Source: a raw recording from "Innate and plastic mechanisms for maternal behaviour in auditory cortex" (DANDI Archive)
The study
The authors imaged calcium in excitatory or inhibitory neurons of the auditory cortex of female mice during pure tones, recorded pup distress calls and calls morphed to be faster or slower. They ask how much of the cortex's sensitivity to pup calls is innate, and how experience with pups and oxytocin shape it.

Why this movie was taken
It is one of many recordings, across animals and sound sets, made to compare neural responses. It shows the left auditory cortex of mouse EV42, a virgin female co-housed with a mother and litter, in vivo. Two-photon imaging of a calcium indicator in excitatory neurons; cells brighten as calcium rises with firing. Prototypical pup calls (most common interval between syllables) were played, but sound times are not stored. One grey panel, 232 frames about 0.26 s apart, 0 to 59.14 s, from raw frames 29-262 of 826. Three-frame running mean (0.8 s), slight smoothing, fixed contrast; no correction for motion or bleaching. The scale is not recorded and the view may be rotated or mirrored. The authors note that the mouse removed the gel under the lens at some point in the recording; whether this falls within the clip is not stated.

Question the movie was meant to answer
Do excitatory neurons in the auditory cortex of a co-housed virgin change their calcium signal while prototypical pup calls are played, and which cells do so?

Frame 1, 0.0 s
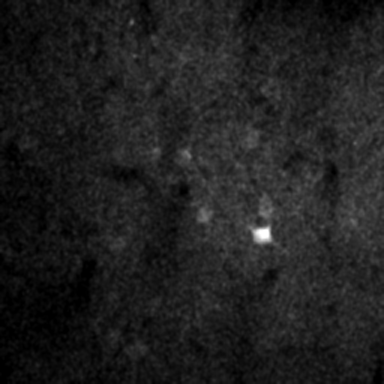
Excitatory neurons of the auditory cortex lie here in a mesh of their own and their neighbours' dendrites and axons, fed by blood vessels. When such a neuron fires, voltage-gated channels admit calcium, the indicator binds it, and the soma brightens within a fraction of a second, then fades over a second or so as calcium is pumped out. In the auditory cortex, sound typically makes only a small share of excitatory cells fire, partly because local inhibition curbs the rest. The experiment asks which cells this virgin, living alongside a mother and litter, recruits to prototypical pup calls.

Most of the population appears to be at low calcium now: a handful of somata stand out only faintly from the diffuse neuropil glow, and many other neurons are probably present but too dim to see at rest. Dark patches and bands are probably vessels, which hold no indicator and shadow tissue beneath. One compact soma, just beside a fainter cell, is far brighter than all others. It may be firing strongly, or it may hold excess indicator or chronically high calcium, as overfilled or unhealthy cells do; whether it fades will help decide. With sound times missing, no signal here can yet be tied to a call.

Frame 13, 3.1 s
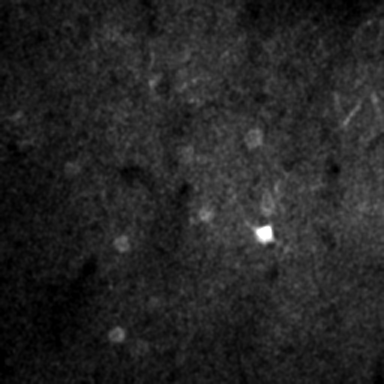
The tissue has probably shifted in depth under the focus, so most of the newly visible neurons cannot be read as newly firing. Two somata on the far side of the field from the brightest cell emerge from about 1.5 s and become ring-like by 3.1 s. That shape is expected when the plane cuts through a nucleus from which the indicator is excluded. Meanwhile a faint cell fades, dendrite segments come into view, and vessel shadows, which carry no calcium signal, change outline. Breathing or movement of the awake brain commonly causes such shifts. Some real calcium rise in the two cells remains possible, but their slow climb over more than a second looks unlike a sharp spike-driven onset.

The brightest neuron stays intense for all 3 s, while its dendrites come into view near 2 s and partly slip away again. A single brief burst would usually have decayed, so sustained firing, chronically high calcium or excess indicator fits better; clipping at this contrast could hide smaller transients.

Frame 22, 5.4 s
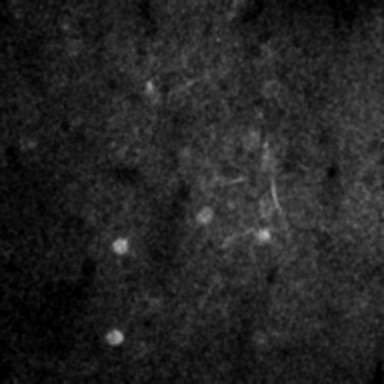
The tissue is probably still moving through the focal plane, so the brightest neuron's long fade cannot be read simply as calcium being cleared. Its soma dims steadily from about 3.6 s and is much weaker by 5.4 s, but a dendrite beside it comes into view as it does so, along with a long process passing nearby. Falling calcium alone would not reveal these processes; a plane sliding toward the edge of the soma could. Its fade therefore does not rule out excess indicator or chronically high calcium. A ring-like soma that appears only around 3.8–4.1 s also fits a passing plane.

The better candidate for firing is one of the two far-side neurons: it nearly disappears by 4.6 s, then brightens sharply by 5.1 s and holds. Its partner brightens less, mostly late. That onset is fast enough for a spike burst, but its earlier ring is now filled in and dendrites emerge at the same time, so refocusing could contribute or explain it.

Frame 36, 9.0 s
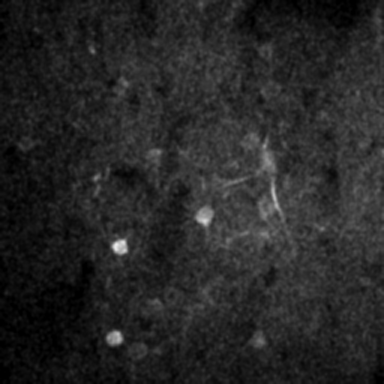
The central neuron is now the best candidate for a calcium rise from firing. Its soma stays dim until about 7.7 s, then brightens clearly by 8.4 s and further by 9.0 s, while the lower of the two far-side neurons barely changes. But it also goes from round to tapered, with a fine process at its tip, so the plane may now be cutting the base of a dendrite; both could contribute.

The tissue certainly moved around 6.7 s: both far-side somata dim together and dendrites blur or vanish, then all recover over the next second, which cells clearing calcium independently would not do. The upper far-side neuron, earlier the best candidate, regains and exceeds its brightness, so refocusing now looks more likely than one burst.

The initially brightest neuron has almost vanished while a dendrite beside it remains, probably because its soma has left focus. Nearby, a soma and the processes converging on it become clearer, as expected if the plane now runs along a dendritic tree.

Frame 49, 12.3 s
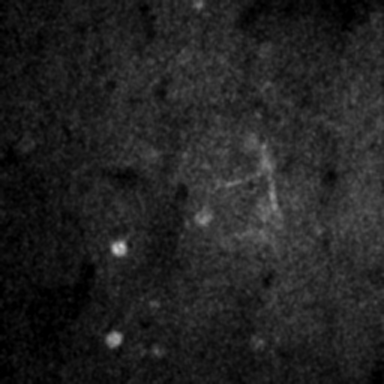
The central neuron now gives the strongest, though still unproven, case for a burst of firing: it drops quickly between 9.0 and about 10.0 s, then holds a low level, much as calcium being cleared after spikes would look. Refocusing contributes, since its tapered tip disappears and the lower far-side neuron dims over the same second. But by 11.8 s that neuron and a nearby dendrite have largely recovered, while the central cell has not, which a simple return of the plane would not explain. Fine processes elsewhere stay lost, however, so the plane has not fully come back.

The upper far-side neuron stays bright throughout, only dimming late as a darker centre, probably its nucleus, reappears. Steady brightness fits tonic firing or high indicator better than a single burst. A wedge-shaped soma beside the short, broad vessel shadow, almost dark before 9.0 s, brightens several-fold to a peak near 10.5 s and is largely gone by 11.8 s. It may have fired, but its climb over more than a second, and small processes nearby that come and go, leave refocusing open. By 12.3 s, dendrites blur and several faint somata wane together, suggesting renewed movement rather than coordinated silencing.

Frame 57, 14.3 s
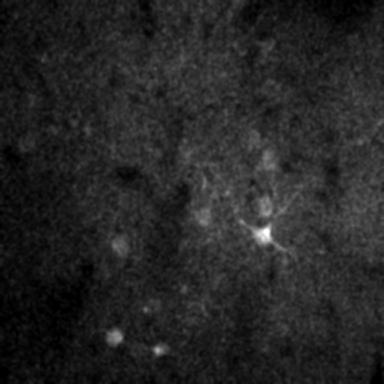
The tissue is moving steadily through the focal plane, carrying one set of neurons out of view and another in. On the side of the field opposite the two far-side cells, dendrite segments disappear from about 13.1 s, and two somata sharpen in their place, one ring-like by 13.6 s as if cut through its nucleus. An intense soma then emerges beside it at 14.1 s and by 14.3 s shows tapering dendrites on several sides. A spike burst could light a cell this quickly, but with its surroundings changing too, refocusing probably explains most of its appearance. Judging by its place beside a fainter soma, it is probably the initially brightest neuron returning, which would strengthen the case that its earlier fade was loss of focus.

The upper far-side neuron dims progressively, more likely leaving focus than clearing one burst. The small soma next to the lower far-side neuron brightens about threefold from 13.1 to 13.8 s. That neuron also rises by nearly half between 12.8 and 13.6 s, then slips back, so a shared movement of the plane could lift both; firing in either is possible but unproven.

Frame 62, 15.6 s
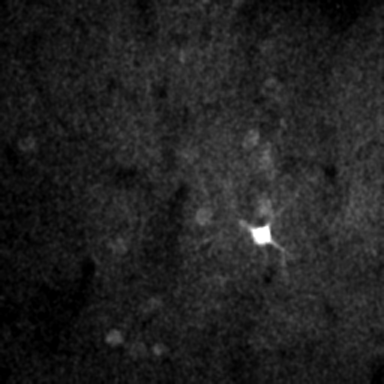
The focal plane is probably still sliding through the tissue, now settling on the intense neuron's soma. Its cell body widens from a small triangle to a broad, four-cornered profile by about 15.1 s, then holds, while its dendrites change: the branch curving up past its neighbour shortens and a thin descending branch appears. A calcium rise alone could brighten the cell but would not swap branches this way. The return of this steady glare beside the same fainter soma supports its being the initially brightest neuron, with sustained high calcium or excess indicator. The soma is now clipped, so a burst on top would go unseen.

Elsewhere, the upper far-side neuron nearly vanishes, while two somata near the intense cell gain clearer outlines, again suggesting refocusing. The small soma beside the lower far-side neuron fades within about a second, a time course that would fit calcium clearance. However, that neuron also dims somewhat and a faint soma emerges between them, so its earlier rise remains unproven as firing.

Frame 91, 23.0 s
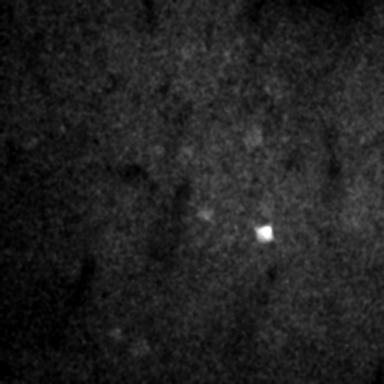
The tissue keeps shifting in depth, so most of this slow dimming probably reflects neurons leaving focus rather than a coordinated fall in firing. The intense neuron's dendrites shorten by 18.2 s, partly return at 19.5 s, then disappear by 21.8 s. Its soma stays glaring but shrinks and dims at its edges by 23.0 s, as expected if the plane nears one face of the cell. Seven seconds of unbroken brightness again favours chronically high calcium or excess indicator over one burst. The fainter soma beside it turns ring-like, then almost vanishes.

Two changes are more cell-specific. The lower far-side neuron, already much dimmer than before, brightens by more than half to about 17.4 s and returns by 18.2 s with the same round outline, as a brief, weak burst might. It then sinks further between 19.5 and 20.5 s while the faint soma next to it persists; its calcium may have fallen, although a small tilt or depth shift could do the same. A soma just beyond the end of the elongated vessel shadow roughly doubles by 20.5 s and fades by 21.8 s, a time course that would fit a brief burst, but brief refocusing remains possible.

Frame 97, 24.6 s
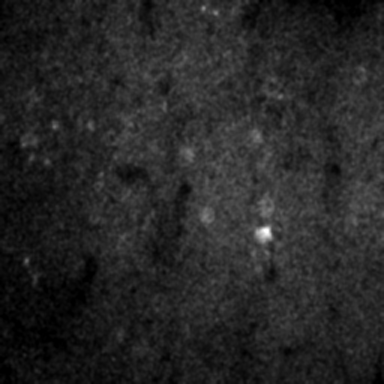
The tissue has probably stepped to a different depth under the focus, replacing part of the sampled population rather than recruiting it. Between 23.8 and 24.1 s, clusters of small bright points appear together at two distant edges of the field and persist; they are probably dendrites or other processes cut across. The fainter soma beside the intense neuron returns as a ring, and another faint ring emerges near the far vessel shadow. The central neuron changes from tapered to round with a darker centre while its brightness stays level, as expected if the plane moves from a dendrite base into the nucleus-bearing cell body.

The intense neuron dims and becomes less uniformly glaring, but the same shift could explain this without falling calcium. The soma just beyond the end of the elongated vessel shadow, which also stood out near 20.5 s, brightens mainly at 24.6 s, after the main step, so it is a weak candidate for firing; whether it decays while its neighbours stay in focus would help decide.

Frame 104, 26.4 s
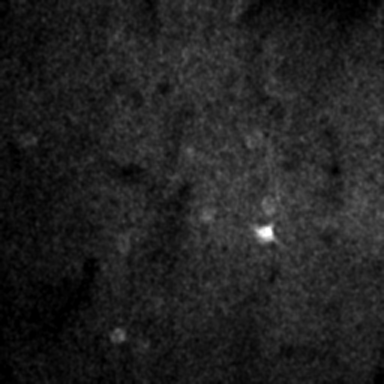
The tissue is probably moving through the focus again, since processes appear and vanish too fast to reflect growth, and widely separated structures change together. Thin dendrite segments sharpen near the elongated vessel shadow by 25.1 s and are mostly lost by 25.9 s, while the scattered bright points seen at the field's edges also disappear. The intense neuron regains its glare and angular outline, with a fine process at one corner, so its previous dimming is better read as defocus than falling calcium.

The soma just beyond the end of that vessel shadow holds until 25.1 s, then shrinks to a faint spot. The decay would fit calcium clearance, but the shrinking profile and lost dendrites favour the plane leaving the cell.

The lower far-side neuron is the best candidate for firing, though a weak one: barely visible at first, it brightens between 25.6 and 26.1 s and holds as a ring, while the faint cell beside it does not brighten. It regains only about a third of the brightness it reached near 12 s, and a plane reaching its nucleus could also produce that ring, so firing remains unproven.

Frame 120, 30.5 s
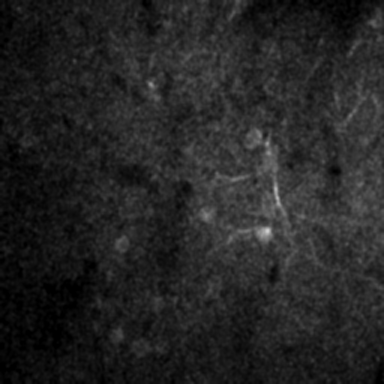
The tissue is probably sliding through the focal plane again, from the intense neuron's cell body to a layer of dendrites. Its soma first broadens, with dendrites at opposite corners by 27.6 s, then dims steadily from about 28.4 s and loses its glare by 30.5 s. Meanwhile a long process beside it appears by 29.2 s, together with dendrites at the distant edge of the field, and a branch beside the soma emerges at 30.5 s. The fade at 5.4 s came with the same kind of dendrite and long process, so this repetition strengthens the case for loss of focus over calcium clearance. The fainter neighbour is a clear ring at 29.2 s, then nearly vanishes.

The lower far-side neuron, the previous candidate for firing, dims by 27.1–27.6 s, as calcium clearance could produce. However, it partly recovers around 29.2 s and fades again as the plane shifts, so it remains unproven. The upper far-side neuron, lying across the vessel shadow from the intense cell, returns as a dim ring by 30.5 s, probably as the plane reaches its nucleus.

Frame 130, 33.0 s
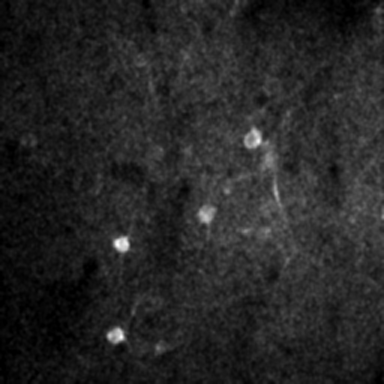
Several separated neurons probably fire here, giving the strongest evidence so far. Between 32.5 and 33.3 s a ring-like soma beside the tapered neuron rises about fourfold while keeping its ring, as expected if calcium rises in the cytoplasm around a nucleus lacking indicator. Over the same half second the lower far-side neuron climbs from a dim ring to a glare, also about fourfold, and the central neuron more than doubles. They may be firing to a shared input, possibly a call, though no sound time can confirm that.

The upper far-side neuron leads them but is harder to read. It is a dim ring until 31.2 s, brightens sharply by 31.7 s and glares by 32.3 s. Its onset coincides with a depth shift, because a soma across the field and small processes beside the short vessel shadow appear with it, and it was similarly bright near 9 s, when the same structures were in view. But those structures fade again by 32.8 s while the neuron stays bright and rises further, which fits repeated spiking better than refocusing alone. The intense cell and its side branch continue to fade as the plane moves.

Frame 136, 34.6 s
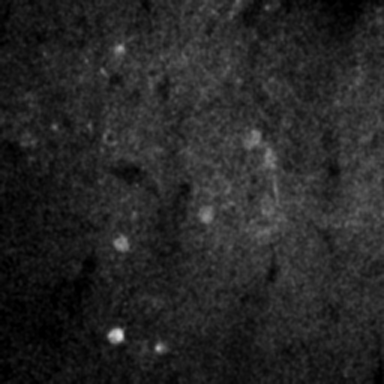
The neurons that lit up near 33 s now probably clear calcium at different times, strengthening the case that they had fired. The ring-like neuron peaks at about 33.3 s and loses half its rise within 0.8 s. The upper far-side neuron starts fading slightly later and is down to less than half by 34.6 s, while the central neuron drops mostly by 33.8 s and then holds. Much of this decline begins while nearby dendrites remain visible, so pumps and buffers removing calcium after spiking explain it better than defocus alone.

The lower far-side neuron stays near its peak for almost a second, probably through continued firing, and then begins to dim from about 34.3 s. Because it was a dim ring before 32.5 s, high resting calcium does not explain its brightness. This staggered decay argues against a single tissue movement dimming them all.

From about 34.1 s the plane does shift, contributing to the later dimming: the ring fills in, the curved dendrite above the lower neuron vanishes, and distant bright points and a small ring appear. The small soma beside the lower neuron also brightens then, so its rise is a weak candidate for firing.

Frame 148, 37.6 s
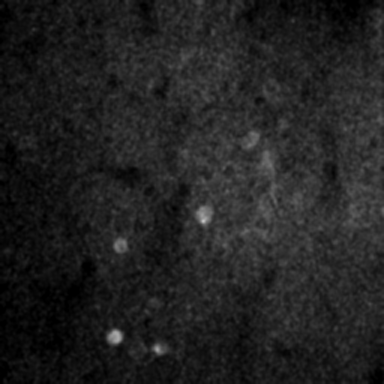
The central neuron probably fires a burst of spikes here, the clearest in the movie so far. Its soma is in focus but dim until 35.1 s, glares by 35.6 s with much the same round outline, holds to 36.1 s, then loses most of its added brightness by 37.1 s, as expected when calcium enters during spiking and is then pumped out. Its immediate neighbours do not jump with it. A fine process below the soma lights up and fades alongside it; calcium probably rises there too, although whether it is dendrite or axon cannot be told. The same cell tapered into a process at 9.0 s, so that brightening may also have been firing.

The lower far-side neuron, still fading until 35.1 s, turns round and regains its 33 s brightness by 36.1 s, slightly behind the central cell, then declines through 37.6 s. It probably fires a second burst, as the two cells also rose together near 33 s. The tissue moves as well: a distant small soma vanishes by 35.6 s, branching dendrites near the long process appear around 36.1 s and fade by 37.1 s, and the small soma beside the lower neuron brightens over the same half second, so depth may add to this second rise.

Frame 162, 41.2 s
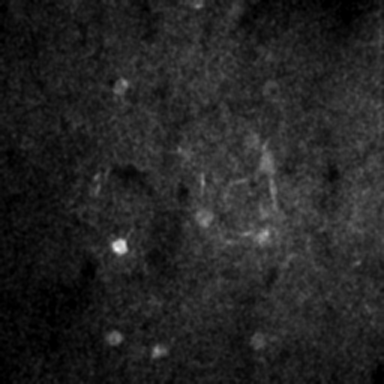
The lower far-side neuron is probably clearing calcium as its spiking ends, while the upper one brightens. The lower cell declines smoothly from 37.6 s, halves by about 38.7 s and settles at a dim level by 39.7 s, while the small soma beside it stays in focus; a shared loss of focus explains this poorly.

The upper far-side neuron jumps from a dim ring to more than twice that brightness between 38.1 and 38.9 s, then drops back by 39.9 s. A burst could produce this, but its outline becomes more angular and a branch beside the intense neuron comes into view at the same time, so refocusing is about as likely.

The central neuron keeps fading, probably the tail of its earlier burst, and has not recovered by 41.2 s.

The tissue then moves. Most somata blur at 39.9 s, and by 40.7–41.2 s dendrite segments, a soma with processes converging on it and other distant somata emerge across the field. These cells are probably entering focus rather than firing together. The upper far-side neuron is brightest again at 41.2 s, in the same set of structures that surrounded it when it was bright near 9 and 32 s, so depth probably accounts for much of this second rise.

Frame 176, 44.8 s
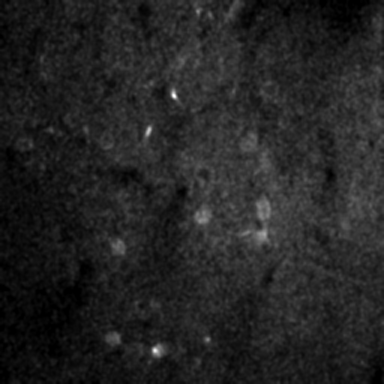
The tissue is probably moving through the focal plane twice, first onto the intense neuron's cell body and then beyond it. Its soma jumps to a four-cornered glare with corner dendrites at 41.7 s, while the horizontal branch beside it disappears. By 44.8 s it has dimmed and a side branch is back. Its neighbour meanwhile resolves into an oval ring as the nearby tapered neuron and its long process fade, so this is better explained by refocusing than by a burst.

The upper far-side neuron fades over about three seconds while staying outlined. Calcium clearance as firing wanes could explain this, but the ring seen late suggests that depth contributes.

Around 44.3–44.8 s, two short, intense segments appear, probably dendrites cut obliquely, with faint rings and points elsewhere. Local dendritic calcium is possible, but such scattered arrivals favour a new plane. The small soma beside the lower neuron brightens with this shift, as it did near 34 s, which further weakens its case for firing.

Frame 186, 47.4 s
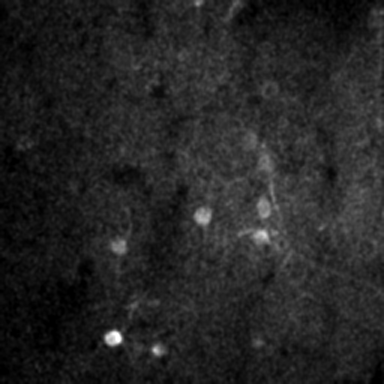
The lower far-side neuron probably fires a burst at the end of this interval, its first strong rise since it dropped near 38.9 s. It brightens in two steps. The first, around 46.1 s, coincides with a depth shift and may be mostly refocusing. The second comes between 46.9 and 47.4 s, when an already sharp soma jumps to a glare with the same round outline while the small soma beside it barely changes. Dendrites appearing nearby leave some room for further movement.

The central neuron brightens over the same period, from about 46.6 s, and the fine process below its soma faintly returns, as during its burst near 35.6 s. The two may share input, possibly a call, but sound times are missing.

The tissue moved first: the two short, intense segments fade by 46.1 s as the intense neuron's soma brightens, and the tapered neuron's long process follows by 46.9 s. Those segments held for about a second and left with the plane, supporting obliquely cut processes over a local calcium event.

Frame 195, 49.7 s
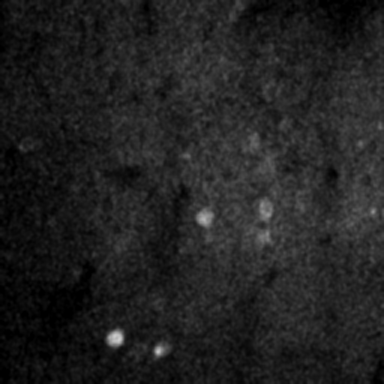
The central neuron probably completes a burst here, its calcium still rising when the frames begin. Its already sharp soma brightens to a glare by 48.1 s, then dims by about 48.6–48.9 s and more slowly afterwards, as expected when spiking slackens and calcium is pumped out. The process below it strengthens with the soma and is nearly gone by 49.2 s, repeating the pairing seen near 35.6 s. Calcium may rise there too, but the plane could also be crossing it.

The lower far-side neuron holds its glare to about 48.9 s and then dims only modestly, so it probably keeps firing longer. The two cells' different peaks fit overlapping activity better than one shared movement, though not necessarily a shared input.

The tissue does move: the intense neuron's horizontal branch and the tapered neuron's long process disappear by 48.1–48.6 s, while the oval neighbour regains its ring by 49.7 s. The upper far-side neuron fades with its dendrite, probably leaving focus rather than falling silent.

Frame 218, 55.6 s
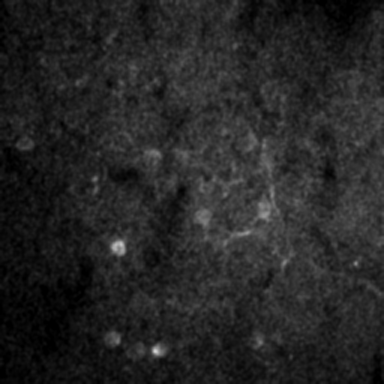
The soma just beyond the end of the elongated vessel shadow, near the central cell, probably fires a strong burst here. It is almost invisible at 50.7 s, glares by 51.5 s, loses most of that by 52.7 s and is a faint trace by 54.5 s, as expected when spiking admits calcium that pumps then remove. The central neuron and the oval ring barely change as it fades, which argues against defocus. The tissue does move at its onset, since the upper far-side neuron and a short process above the central cell appear with it. But this soma brightened only weakly near 20.5 and 24.6 s, so refocusing alone is unlikely to produce such a glare.

The lower far-side neuron drops by 50.7 s, wavers, then ends as a dim ring while the small soma beside it stays bright; its sustained firing has probably ended. The central neuron's burst tails off to a steady low level.

By 55.6 s the plane has shifted again: the intense neuron's horizontal branch and the long process return as its soma vanishes. The upper far-side neuron jumps to a bright ring with this shift, so firing and refocusing cannot be separated there.

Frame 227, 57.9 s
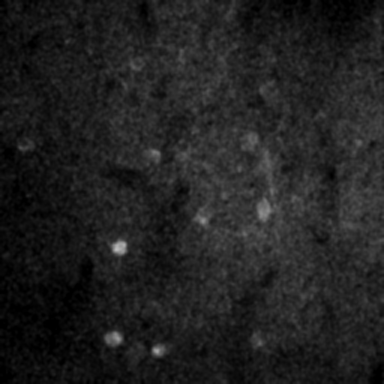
The wedge-shaped neuron beside the short, broad vessel shadow probably fires here, though a depth shift helps bring it into view. It is faintly outlined at 55.6 s, climbs to a peak near 56.8 s, then loses half its rise within 0.8 s while keeping its shape, as expected when calcium from spiking is pumped out. Its rise begins as the upper far-side neuron, dendrites and small processes by the short vessel shadow all come into view, the same company in which it brightened near 10 s, so refocusing probably contributes to the onset. It peaks about twice as bright as then, which favours added calcium. The oval ring and the central neuron change little during its early fade, which argues against simple defocus.

The plane does move: the intense neuron's horizontal branch largely disappears by 56.8 s, and a small ring-like soma appears around 56 s, then is lost by 57.1 s. The upper far-side neuron stays bright to about 57.1 s and then fades by nearly a third, so sustained firing and refocusing cannot be separated there. The lower far-side neuron brightens modestly from about 56.6 s while the small soma beside it does not, suggesting renewed firing, but its ring also fills in, so depth may contribute.

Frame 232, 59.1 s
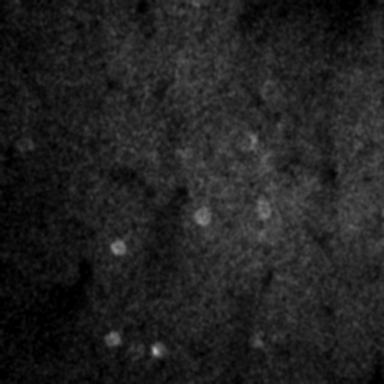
The tissue probably shifts through the focal plane once more as the clip ends, rather than a new set of neurons firing. Between about 58.1 and 58.6 s, the central neuron, small and tapered just before, becomes rounder, and it then settles with a slightly darker centre while its brightness hardly changes. The long process nearby fades, and the oval soma beneath it changes from filled to ring-like. Calcium does not reshape cells this way; a plane moving from dendrite bases into nucleus-bearing cell bodies would.

The wedge-shaped neuron beside the short, broad vessel shadow is barely detectable by 58.6 s. Its earlier fade still fits clearance after a burst, but this final loss is probably partly defocus. The upper and lower far-side neurons dim gradually while the small soma beside the lower one stays bright. Their firing may be waning, though depth may contribute.

Overall, a few neurons show convincing burst-like rises, but without sound times none can be assigned to pup calls.

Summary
Excitatory neurons of the auditory cortex report firing through calcium: spikes open voltage-gated channels, the indicator binds the calcium that enters, and pumps then clear it over a second or so. Here most neurons stayed dim, while a few brightened at different times. The most convincing rises exceeded anything the same cell showed when similar surroundings were in focus: a ring-like cell beside the tapered neuron (33.3 s), the soma at the end of the elongated vessel shadow (51.5 s) and the central neuron (35.8 and 48 s, more weakly near 9 and 33 s). The lower far-side neuron (33.5, 36 and 47.6 s) and the wedge-shaped cell (56.8 s) probably fired too. Most lost half their rise within about a second; the lower far-side neuron took 1.5 to 2.6 s.

The tissue also moved repeatedly through focus, including near 6.7, 14, 24, 30, 41, 55.5 and 58 s, swapping dendrites for somata. The upper far-side neuron brightened largely whenever one particular plane returned (9, 32, 41 and 56 s), although it stayed high at 33.3 s after that plane had gone. The intense neuron's appearances and losses mostly followed these shifts, so its brightness more likely reflects chronically high calcium or excess indicator than discrete bursts.

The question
This movie answers the question only partly. Some excitatory neurons of this co-housed virgin probably did change their calcium during the recording, best shown at 32.5–34.6 s (several neurons), 35.1–37.1 s (central neuron), 46.9–49.7 s (central and lower far-side neurons) and 50.7–52.7 s (the soma at the end of the vessel shadow). Whether any responded to prototypical pup calls cannot be judged, because sound times are missing and the same rises could be spontaneous or linked to movement. Silent cells cannot be called unresponsive either, since many left focus. Nor can one animal's clip separate innate sensitivity from experience or oxytocin.

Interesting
1. The central and lower far-side neurons rose together three times, near 33, 36 and 47–48 s, more than chance alignment predicts; a ring-like cell joined only the first. They may share input, from sound, arousal or movement. However, the focal plane was also similar at these times, and another recording of this field showed only weak coupling. Confidence is moderate for firing, low for a shared cause. Motion-corrected correlations, compared with logged calls and silent trials, would test it.

2. The intense neuron glared whenever its soma was in focus. It may be overfilled or unhealthy; nuclear build-up of common calcium indicators accompanies disturbed calcium handling and damage in cultured neurons (PMC5904127). Such a cell could bias response counts. Confidence is moderate. A z-stack showing whether indicator fills its nucleus, with repeat imaging over days or a calcium-independent marker, would help.

3. A fine process below the central neuron brightened with its soma near 35.6 s and again around 47–49 s, and did so in another recording of this field. It is probably that cell's own dendrite or axon, with spikes carrying calcium into it, but a shared focus could still contribute. Confidence is moderate. Tracing in a z-stack and faster imaging with a structural marker would decide.

